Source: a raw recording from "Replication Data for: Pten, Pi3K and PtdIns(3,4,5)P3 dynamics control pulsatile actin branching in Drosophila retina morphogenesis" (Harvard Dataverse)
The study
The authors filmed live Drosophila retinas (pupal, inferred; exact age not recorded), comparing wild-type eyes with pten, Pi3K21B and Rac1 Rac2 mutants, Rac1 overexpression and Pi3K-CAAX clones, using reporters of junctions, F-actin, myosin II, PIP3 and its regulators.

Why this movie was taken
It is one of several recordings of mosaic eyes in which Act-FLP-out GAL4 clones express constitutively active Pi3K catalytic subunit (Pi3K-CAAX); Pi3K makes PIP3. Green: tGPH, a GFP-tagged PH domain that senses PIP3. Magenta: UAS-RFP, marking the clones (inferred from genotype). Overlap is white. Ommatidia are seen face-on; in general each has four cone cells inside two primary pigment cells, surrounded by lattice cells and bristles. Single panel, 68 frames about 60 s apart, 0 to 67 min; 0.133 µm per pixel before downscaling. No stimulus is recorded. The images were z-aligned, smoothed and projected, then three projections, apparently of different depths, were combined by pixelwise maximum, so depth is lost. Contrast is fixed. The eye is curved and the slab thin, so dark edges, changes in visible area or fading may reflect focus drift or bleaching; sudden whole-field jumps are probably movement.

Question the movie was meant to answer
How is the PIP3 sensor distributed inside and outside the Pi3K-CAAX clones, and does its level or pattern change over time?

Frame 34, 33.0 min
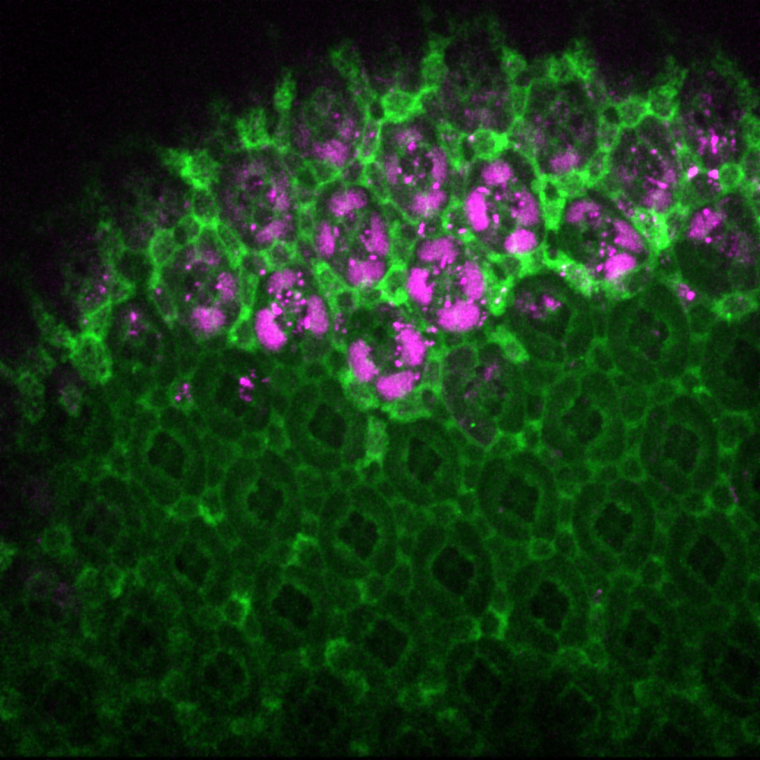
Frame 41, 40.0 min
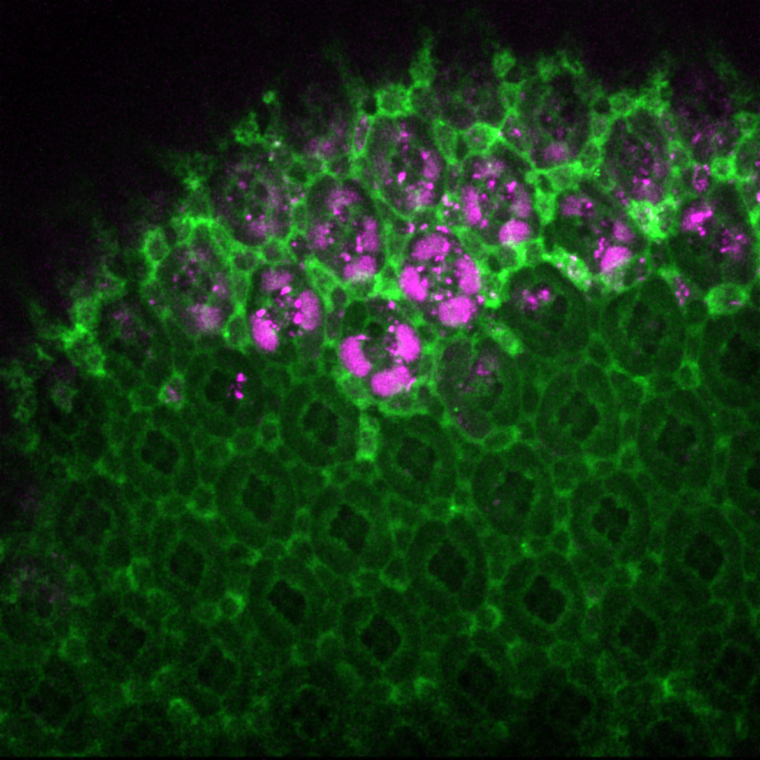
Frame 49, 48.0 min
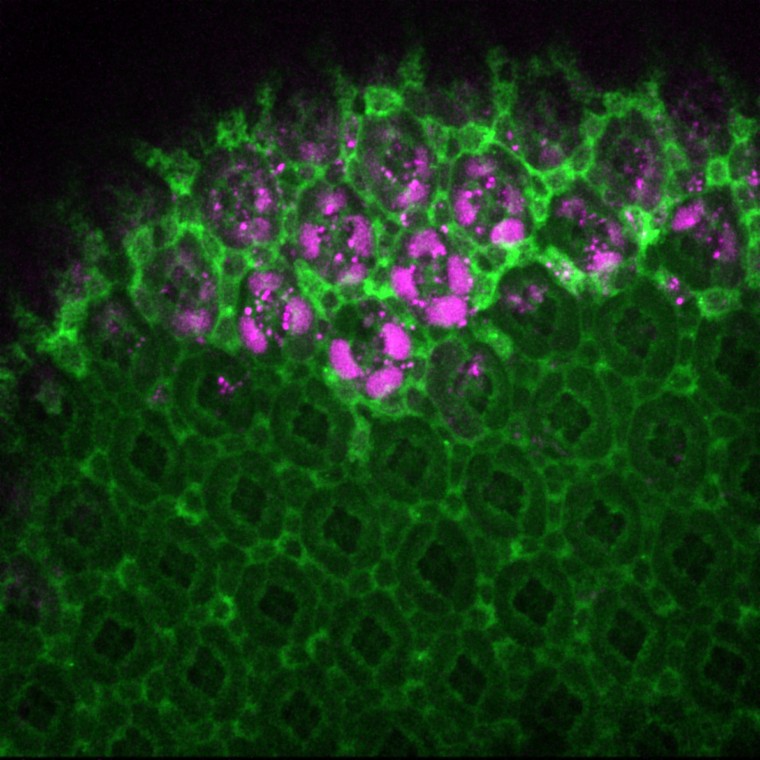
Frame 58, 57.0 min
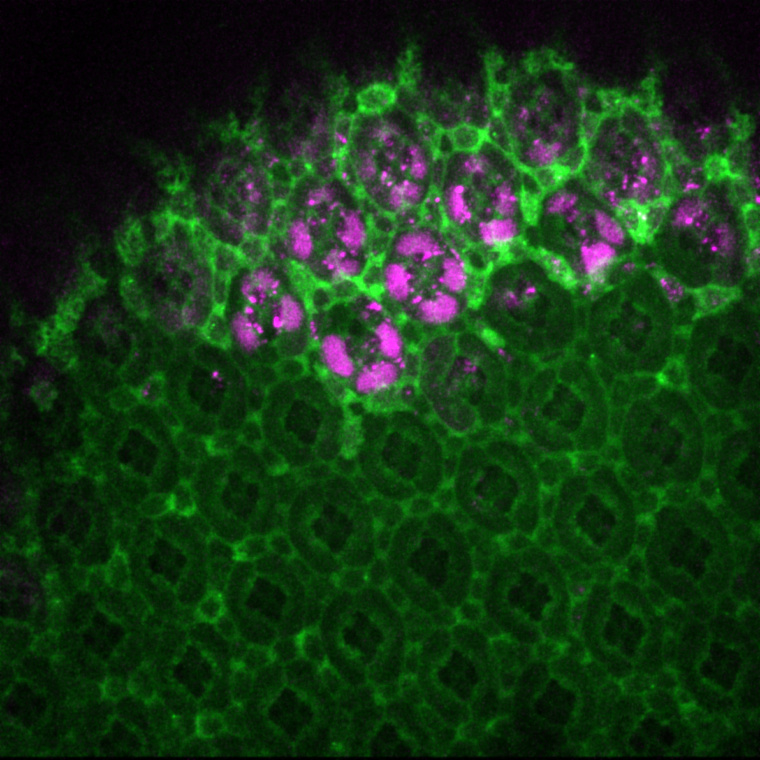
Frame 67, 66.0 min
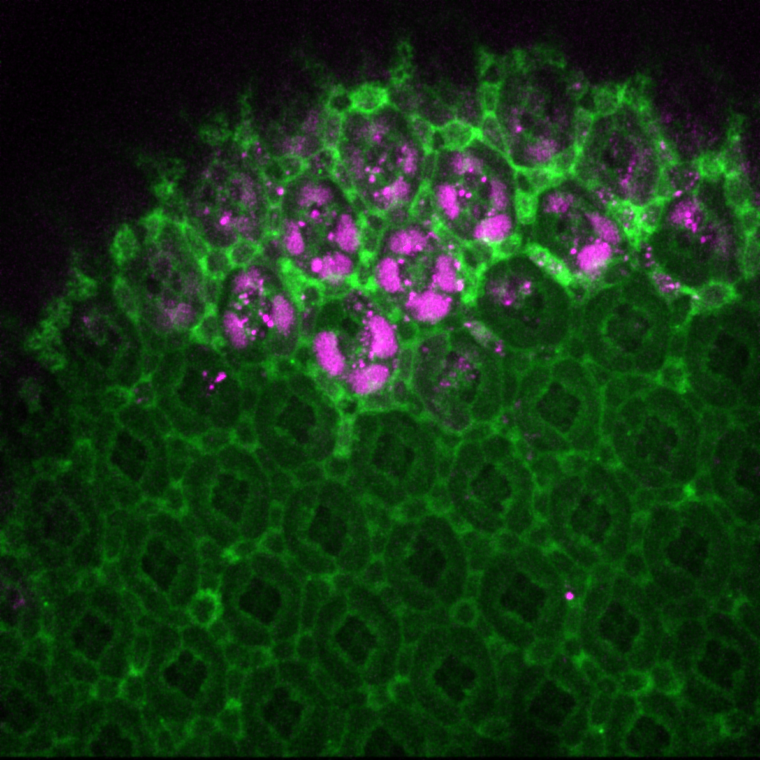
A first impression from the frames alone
An isolated Pi3K-CAAX lattice cell shortens, then loses tGPH while its RFP becomes visible. Frames: the cell is bright and filled at 33 min, shorter by about 57 min, grainy with RFP at 63 min, and pale with RFP at 65-67 min. Neighbouring clone membranes stay bright and nearby unmarked outlines stay sharp, so whole-field focus loss or bleaching fits poorly. Knowledge: a cell with membrane-anchored Pi3K should keep making PIP3. Inference: the cell may be constricting its apex and delaminating among low-PIP3 neighbours. Alternatives are PIP3 falling despite constant Pi3K (Pten, lost substrate or lost apical membrane), or the slab cutting deeper into this cell alone.

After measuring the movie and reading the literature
One eye cell shrinks and loses its signal
In a living fly eye, one cell forced to make the membrane lipid PIP3 shrinks over about 10 minutes, then loses most of its PIP3 signal in about 8 minutes while its red marker brightens; it may be leaving the tissue surface, but the movie ends before that can be seen.

The decisive tests could not be run: there is no unprojected stack, junction or death marker, RFP-only clone, or later footage of this eye. What can be said is what one cell does.

A lattice cell expressing membrane-targeted Pi3K at a clone edge stays large and rich in the PIP3 sensor for about 50 minutes. Its area then falls from 724 to 413 pixels between frames 51 and 61. The sensor concentrates, its core signal peaking near 209. From about frame 59 the red marker rises, from 39 to 91 by frame 68; from frame 62 the sensor becomes grainy and collapses. Its summed signal falls by about 61%, partly through shrinkage. The core ends at 120-124, well below its peak but no lower than in the first ten frames. Shortening begins later than the first reader stated, and red was faintly present throughout.

Whole-field focus change or bleaching fits poorly: another near-isolated clone cell and unmarked membrane contrast stay stable. A third clone cell loses red and some green, so clone cells do vary. Projection remains a real concern. The main movie is a maximum of three projections, and a local change in depth could produce both the pale apex and brighter red body.

Movie_4, one of three other Pi3K-CAAX movies, has three similar cells. In two of the three, both signals are later gone and outlines look closed; the third is unfinished. These make departure from the apical surface my preferred reading, at about 60%. The support is imperfect. Sensor returns at the tracked point of the first cell; the second lies near the curved edge and its red patch was judged by eye; shrinkage was measured only in the focal cell. Neither of the other two clone movies gave a clear case. Across clone tracks, green and red are weakly positively related in all four movies. In one wild-type movie, the five largest interior sensor falls showed no clear cell loss, but it has no red marker and few comparably bright cells.

Isolation among low-PIP3 neighbours is not supported: one of two near-isolated cells changed, and the three similar cells sit within clone territory. An effect of Pi3K on departure is untested; excess lattice cells are normally removed in this tissue (PMC1950886 abstract).

The nearest paper opened, PMC7132776, already describes apical constriction before delamination and death in fly abdominal cells. What may be new is only the order of PIP3-sensor peak, red rise and sensor collapse in a retinal Pi3K-CAAX cell. The source paper could not be found, so even that may be reported there.

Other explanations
1. Local change of depth with an intact apex outside the slab, about 20%. For: the main movie is a maximum of three projections, and RFP looks stronger in cell bodies; depth is lost. Against: the nearby clone cell and unmarked contrast are stable.
2. Reversible contraction/PIP3 pulse caught mid-cycle, about 12%. For: wild-type tGPH flares rise and fade within minutes; focal core tGPH ends at its early level; tGPH returns at one movie_4 point. Against: the RFP rise (12.5 SD) and measured shrinkage are not explained.
3. PIP3 or tGPH loss without leaving (Pten, lost substrate, or GFP quenching in an acidifying or dying cell), about 7%. Not separable here.
4. Whole-field focus, bleaching or tracking error, about 1%. Against: checks.

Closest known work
Nearest opened: PMC7132776 (passages): Drosophila abdominal larval epithelial cells constrict apically, then delaminate and undergo apoptosis. Same: constriction before leaving. Differs: other tissue; no PIP3 sensor or Pi3K activation in the passages read.
PMC5520696 (opened, passages): polar cells in the fly ovary constrict apically and basally, detach, and form apoptotic corpses. Differs: hours, other tissue, no PIP3 readout.
PMC7210301 (opened, passages): Ras/MAPK and PI3K/AKT/mTOR are needed for basal extrusion in the fly accessory gland. Same: PI3K and cells leaving. Differs: tumour model, other tissue.
PMC1950886 (abstract; a check returned only reference passages): programmed death removes excess interommatidial cells in the pupal retina. Same tissue and cell class.
PMC9233712 (abstract only): caspase-dependent extrusion in the pupal notum starts with microtubule disassembly.
Left as possibly new: the order of PIP3-sensor peak, RFP rise and sensor collapse in a single shrinking Pi3K-CAAX retinal cell. The source paper may already contain it.

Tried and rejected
Whole-field focus loss or bleaching: not supported. Duplicate frames: none.
A general inverse tGPH-RFP relation in clone cells: not found; Spearman weakly positive in 4 of 4 movies (0.09 to 0.28). Among tracks with tGPH falling over 25%, RFP rose over 10 in 2% of 51 (main), 15.4% of 78 (movie_4), 10% of 90 (movie_5) and 9.4% of 32 (frames 1-60), versus 3.8, 2.9, 5.1 and 8.7% of flat tracks; so pairing is enriched in movie_4 and perhaps movie_5, not in the main movie. Tracks overlap, so these are not independent cells.
The focal cell appears in a check only in a window (46-65) ending before the collapse (tGPH ratio 0.92, RFP +29); the earlier search gives ratio 0.8, RFP +49 (frames 49-68).
Other automatic hits looked like RFP puncta, tracking shifts or reshaping.
First wild-type search picked field edges. Interior repeat: 30 of 1,096 overlapping tracks fell over 25%; only the five largest distinct falls were viewed; only 1 track began above 1.8 times local background versus 519 of 1,045 in movie_4, so it is a weak match for bright clone cells.

